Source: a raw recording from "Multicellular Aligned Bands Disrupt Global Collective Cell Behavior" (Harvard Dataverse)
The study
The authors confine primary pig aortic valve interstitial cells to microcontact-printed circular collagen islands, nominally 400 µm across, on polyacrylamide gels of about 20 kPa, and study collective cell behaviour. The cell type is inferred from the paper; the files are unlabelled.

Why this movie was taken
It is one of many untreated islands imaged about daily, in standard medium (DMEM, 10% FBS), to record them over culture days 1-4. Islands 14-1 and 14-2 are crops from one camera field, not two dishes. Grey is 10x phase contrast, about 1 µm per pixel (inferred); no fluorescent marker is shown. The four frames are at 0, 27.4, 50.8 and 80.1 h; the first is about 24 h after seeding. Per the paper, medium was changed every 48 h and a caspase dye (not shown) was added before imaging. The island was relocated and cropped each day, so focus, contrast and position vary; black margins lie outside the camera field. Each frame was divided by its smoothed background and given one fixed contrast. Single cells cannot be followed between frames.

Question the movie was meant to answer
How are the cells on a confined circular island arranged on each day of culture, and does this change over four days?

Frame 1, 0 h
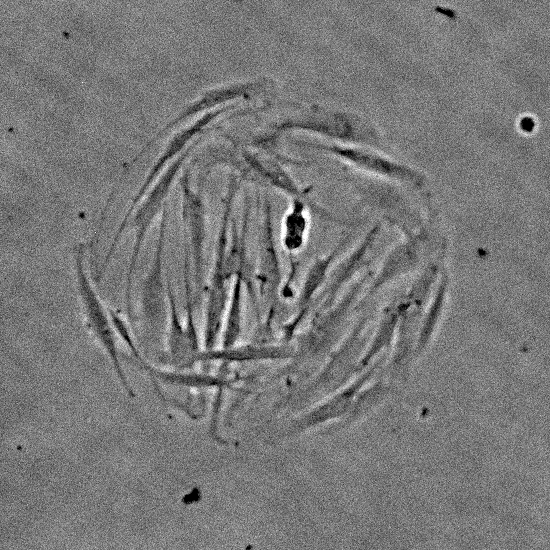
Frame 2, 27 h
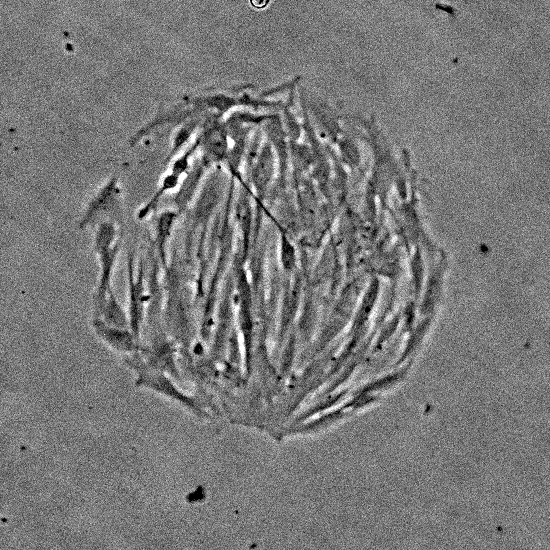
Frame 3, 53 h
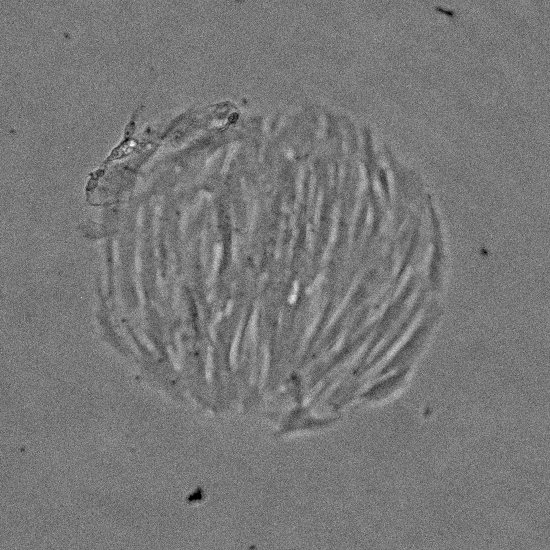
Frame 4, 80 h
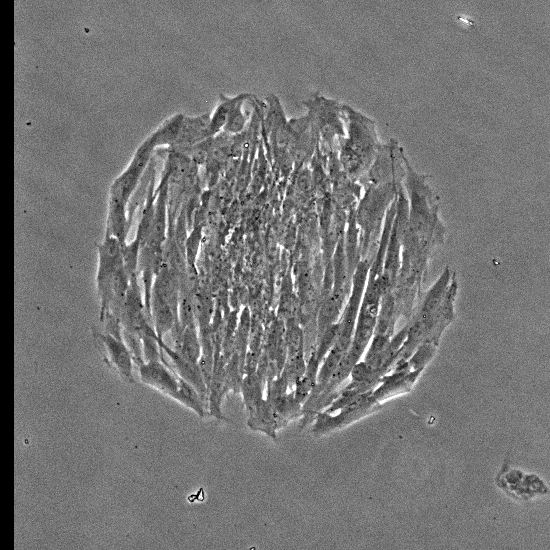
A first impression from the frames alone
Loss of a rim-parallel cell repeatedly accompanies failure of the margin beside it. Three places show the same pairing. The crosswise cap at the non-convergent pole at 27 h is largely gone at 51 h, when that margin has drawn in. The spindle cell across the convergent pole at 51 h is gone at 80 h, when a notch stands there. The spindle cell lining one flank at 51 h is gone at 80 h, when a cleft opens there. The reverse occurs on the other flank: the gap at 27 h becomes a smooth convex edge at 80 h, bordered by a long edge-parallel cell. Cells lying along the rim may act as a hoop that carries tension around the margin and shields end-on or oblique neighbours from peeling inward. The notes treat these as separate events. Daily frames cannot show whether the cell left first or was carried in with the retreating edge.

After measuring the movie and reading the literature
Rim cells do not predict where margins retreat
On one valve-cell island, two of three claimed matches between a vanished rim cell and a retreating edge hold up, but across four islands stretches of edge lined by such cells pulled back about as often as other stretches (27 of 116 against 19 of 94), so there is no sign that the cells hold the edge in place.

Whether a rim cell leaves before or after the edge moves cannot be tested here: visits are a day apart and cells cannot be followed. What can be asked is whether the claimed places match, and whether edges lined by rim-parallel cells last better.

On island 14-1 I registered the four visits on immobile debris; the last is rotated by 1.6 degrees. Two of three pairings hold. At the non-convergent pole the crosswise cap goes and the edge reads about 25-31 px further in at 51 h. That frame is poorly focused, but degrading the 27 h frame to its contrast and noise, with added blur, did not reproduce the shift. On the right flank the spindle and the later 22-23 px recess coincide, although the spindle was itself the margin, the flank was partly recessed at 27 h, and an edge-parallel piece remains just below. The third pairing fails: the convergent-pole spindle lies at x 272-335 and the notch at x 213-242, about 30 px apart. I cannot say whether that margin moved before the spindle left, since poor contrast alone shifts the apparent edge there. The left-flank repair is visible, with a folded, sharply focused strip there at 51 h, which suggests partial peeling (inference).

Across four islands, rim-aligned sectors lost edge in 27 of 116 cases and less aligned sectors in 19 of 94. No threshold choice gave a significant difference, though a small or moderate protection is not excluded. Island by island the result is mixed: 14-1 leans towards protection (3/23 versus 5/24), 26-1 is level, and 6-1 and 17-1 lean the other way. Two early intervals correlate in the protective direction (p=0.08 each) and one late interval against it (p=0.04). In 26-1, several layers of rim-parallel cells line the margin at 27 h, yet two large bites stand there at 51 h.

Loss of rim alignment does accompany loss of edge more than chance (12/27 versus 15/89, p=0.025), but not once 26-1 is left out (6/17 versus 14/72, p=0.21). A retreating edge takes its lining cells along, so this is expected without any hoop.

The best reading, inferred, is local peeling and turnover at the edge of a contractile sheet. Sectors are not independent, two islands are only roughly aligned, and narrow notches escape the mask. The source paper could not be opened; the record is silent. Edge-first peeling of aligned fibroblast sheets is published (PMC13274700), as is loss of circumferential order on confined discs (PMC8478414). What is left as new is a further example on valve-cell islands, not a mechanism.

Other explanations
Hoop protection by rim cells (about 8%): for, 2 of 3 pairings, the left-flank repair and overall co-loss; against, the mislocated notch, similar loss rates with and without rim alignment, 26-1 multilayer rims failing, and a rim-parallel cell still standing outboard at the 26-1 top at 51 and 80 h while the sheet opened beside and behind it (whether it is the same cell is unknown). Order of events untested.
Focus, contrast, processing or registration as the main source (about 10%): background division, fixed contrast and cropping can hide thin lamellae and shift apparent edges, shown at the convergent pole where degrading the 27 h frame moved the edge inward by about 11-50 px; it cannot account for the top pole on the test run, nor for the 26-1 bites. Frames are single images with no projection or averaging described in the record; the raw files were not examined.
Handling or medium change dislodging edges (about 7% as the main trigger): possible, untestable here.

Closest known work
Nearest: PMC13274700 (opened, passages read): dense 3T3 sheets on PDMS peel from their edges, spontaneously or after shaking or medium change, and contract most along the cell axis. Same: edge-first loss of an aligned contractile sheet. Differs: large slabs, mostly deliberate peeling, no rim-cell role.
PMC8478414 (opened, passages read): fibroblasts on 344 um circular islands; 3T3 boundary cells stay circumferential while REF 2c boundary cells go from circumferential at 24 h to radial at 48 h, needing contractility and cell-cell adhesion. Same: loss of rim-parallel order on a confined disc. Differs: no local margin failure or hoop test in the passages read.
PMC10482382 and PMC12527913 (abstracts only): actin cables or purse-string movement at concave edges.
Left as new: only that local edge loss with its lining cells occurs on untreated valve-cell islands; no new mechanism.

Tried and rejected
Withdrawn: that the convergent-pole margin retreated before the spindle left; the degradation control shows that contrast loss alone can give this reading. Withdrawn: that the top-pole draw-in may be just defocus; the same control did not reproduce it. Mask detection of the pole notch failed because closing bridged it, so it was placed from registered images and profiles. Texture ratios at the notch were uninformative because of halos. Thresholding the pole spindle caught only x 282-304, so its full extent was read from the picture. 6-1 losses at 225-315 deg are not trusted because its fitted centre moves. Mechanism searches found no direct hoop test.

